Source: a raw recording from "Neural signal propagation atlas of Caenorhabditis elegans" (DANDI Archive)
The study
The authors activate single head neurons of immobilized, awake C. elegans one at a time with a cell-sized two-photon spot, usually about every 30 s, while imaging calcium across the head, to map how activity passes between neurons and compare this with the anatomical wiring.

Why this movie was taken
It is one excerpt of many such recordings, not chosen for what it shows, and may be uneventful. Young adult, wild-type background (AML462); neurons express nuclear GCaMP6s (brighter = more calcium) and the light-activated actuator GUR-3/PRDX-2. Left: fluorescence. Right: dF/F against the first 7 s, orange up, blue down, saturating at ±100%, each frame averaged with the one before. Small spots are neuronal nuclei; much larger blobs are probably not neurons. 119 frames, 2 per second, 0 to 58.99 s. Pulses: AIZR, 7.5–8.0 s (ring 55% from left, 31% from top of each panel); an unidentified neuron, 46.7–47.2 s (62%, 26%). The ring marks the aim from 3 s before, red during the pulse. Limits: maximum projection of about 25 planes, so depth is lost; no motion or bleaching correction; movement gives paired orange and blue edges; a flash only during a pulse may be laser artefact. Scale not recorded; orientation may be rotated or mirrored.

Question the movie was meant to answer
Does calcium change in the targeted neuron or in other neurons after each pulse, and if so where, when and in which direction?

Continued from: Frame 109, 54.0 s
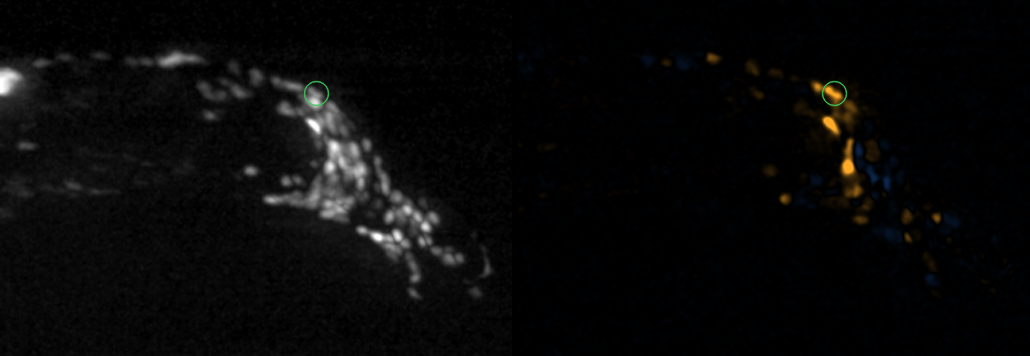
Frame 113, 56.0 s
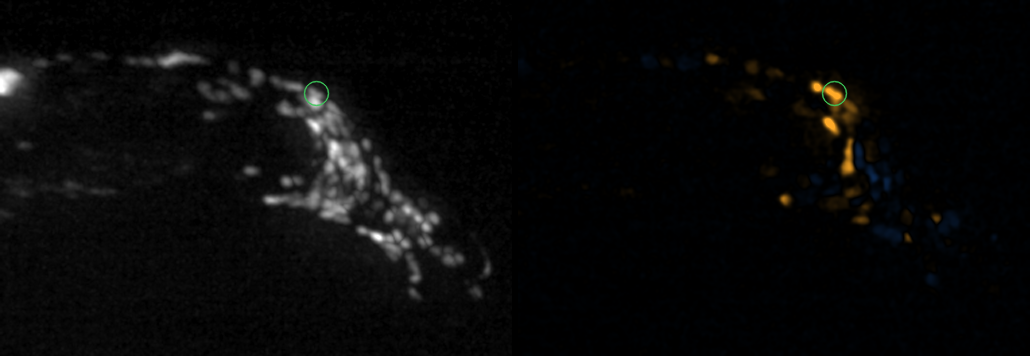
The second target stays in a high-calcium state almost 9 s after its pulse, and the adjoining nucleus on the side away from the nose has joined it at about three times its resting signal. The target's band stays at or near the display limit, so further growth could be hidden, while the brighter nucleus on the aim's inner margin is up by about half. The adjoining nucleus is a compact spot without a strong paired dip, making calcium entry likelier than movement. Its rise began about 2 s after the target's, which would fit gap-junction or slow synaptic drive. Weak excitation at the edge of the spot could also build slowly, and spontaneous activity remains possible.

The compact nucleus deeper in the ganglia holds until 55.5 s and is dimmer at 56.0 s; one frame is too little to call calcium clearance. The compact spot left at the streak's tip has stayed about doubled since the streak vanished, so calcium there is now likelier than displacement. AIZR flickers weakly, and its neighbour stays near the limit in dF/F while its raw signal dulls again, as it has before recovering.

The body beside the narrow rise deeper in the ganglia has faded to about a third below its start while the narrow one has doubled. Each keeps its own position, so they look like two cells changing in opposite directions, though tissue moving in depth could exchange them.

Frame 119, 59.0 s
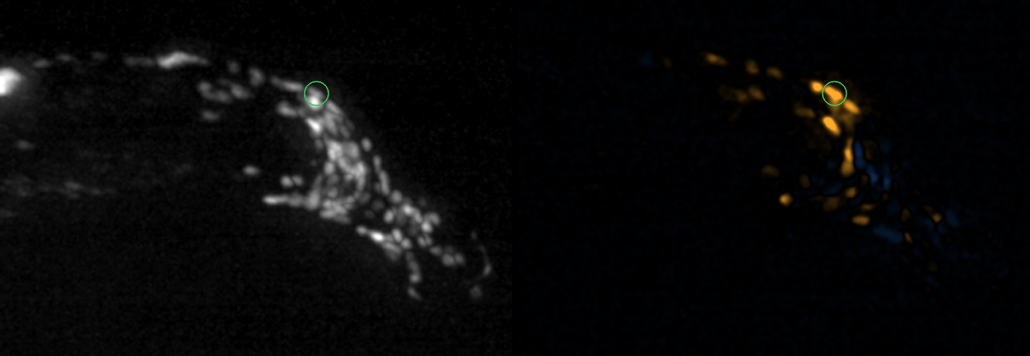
The second target remains in a high-calcium state almost 12 s after its pulse, and activity around it includes nuclei on both sides. The noseward patch, already near double at 56 s, sharpens at 58.5 s into a compact spot about 130–160% up without a strong paired dip, so calcium entry is likelier than movement. The nucleus on the opposite side stays above three times its resting signal, and the brighter one on the aim's inner margin is up by 60–75%. This local activity could reflect coupling or slow synaptic drive, but edge excitation or spontaneous activity fits too. Farther back, several dim nuclei of the file are now up by 60–140%; at least two were rising before this pulse, so the target cannot have started them.

The compact nucleus deeper in the ganglia recovers at 57.0–57.5 s, then weakens, so its earlier dimming was fluctuation and any clearance is only beginning. AIZR stays weakly raised and its neighbour near the limit. Decreases also stand: a ganglion nucleus that was bright at rest is about 43% down, and the body beside the narrow rise is now about 40% down.

Both pulses were followed by delayed, lasting local rises, with rises and falls elsewhere. Without repeats, neither causal spread nor inhibition is established.

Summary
Head neurons exchange synaptic, gap-junction and peptide signals, and nuclear GCaMP6s reports the calcium that follows their activity. Before the first pulse the network stayed near its reference level. The AIZR pulse (7.5–8.0 s) gave a brief flash, probably laser-excited fluorescence. Calcium then rose first in a small cell touching AIZR (from 9.5 s), next in AIZR (from about 10.5 s), and steeply from about 12.5 s in a larger neighbour toward the nerve ring. The neighbour nearly tripled by 16.5 s and sagged only slightly by 59.0 s, while AIZR peaked near +130% at 17–22 s and declined slowly from then on. An inner-edge nucleus rose at 21–23 s and fell from about 39 s.

The second pulse (46.7–47.2 s) met this already active network. The aim returned to baseline after the flash, rose from 48.5–49.0 s and neared the display limit by 53–54 s. Adjoining nuclei followed: one away from the nose from about 51 s, a brighter one on the aim's margin from about 52.5 s, and one toward the nose from about 53 s. Slow depolarization through GUR-3/PRDX-2 could explain the delays, but spontaneous activity remains possible.

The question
The movie answers this partly. Calcium rises at both targets after their pulses: AIZR is a trace at 11 s and clear by 13.5 s, and the second target grows from 49 to 54 s. Other neurons also rise: the small cell touching AIZR (9.5–11.5 s), the larger neighbour (12.5–17 s), the inner-edge nucleus (21–23 s), a compact nucleus deeper in the ganglia (49.5–53 s), and nuclei beside the second target (51–59 s). Some nuclei go down: one that was bright at rest fades from about 14 s to 40% below its start by 40 s, and another drops about 40% late in the movie. The typical nucleus stays within about 2% of its start, so general bleaching does not explain these falls; lower calcium or a local depth change could. Some outer-edge dips began before any pulse. With one pulse per target and no sham control, the movie gives timing but cannot show that any change was caused by the light or passed on from the target.

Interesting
1. The early signal beside AIZR comes from two cells: a small one that leads AIZR and then declines, and a larger one that starts after AIZR but stays high for over 40 s. The first also glowed during the pulse, so the spot may have excited it directly; the second may have a self-sustaining depolarized state. I am fairly sure they are separate, less sure of the causes. Identifying both with NeuroPAL, then aiming at each cell and at empty tissue nearby, would test this.

2. Both targets rise seconds after the light ends. In three other recordings of this dataset, four of six aimed sites also rose 1–5 s after the pulse, which makes a light effect more likely. Slow GUR-3/PRDX-2 signalling or slow nuclear calcium could cause the lag. Repeated pulses, worms lacking the actuator, and cytoplasmic or voltage sensors would test it.

3. Several dim nuclei in the file behind the second target rise late, by 60–140% at the end, and a narrow body deeper in the ganglia brightens while the one beside it fades. At least two of the file nuclei and the narrow body began at 40–46 s, before the second pulse, so a spontaneous shift in network state or slow displacement fits better than spread from the target. Motion-corrected repeats, with and without the pulse, in wild type, innexin mutants, and *unc-13* or *unc-31* mutants would separate these.

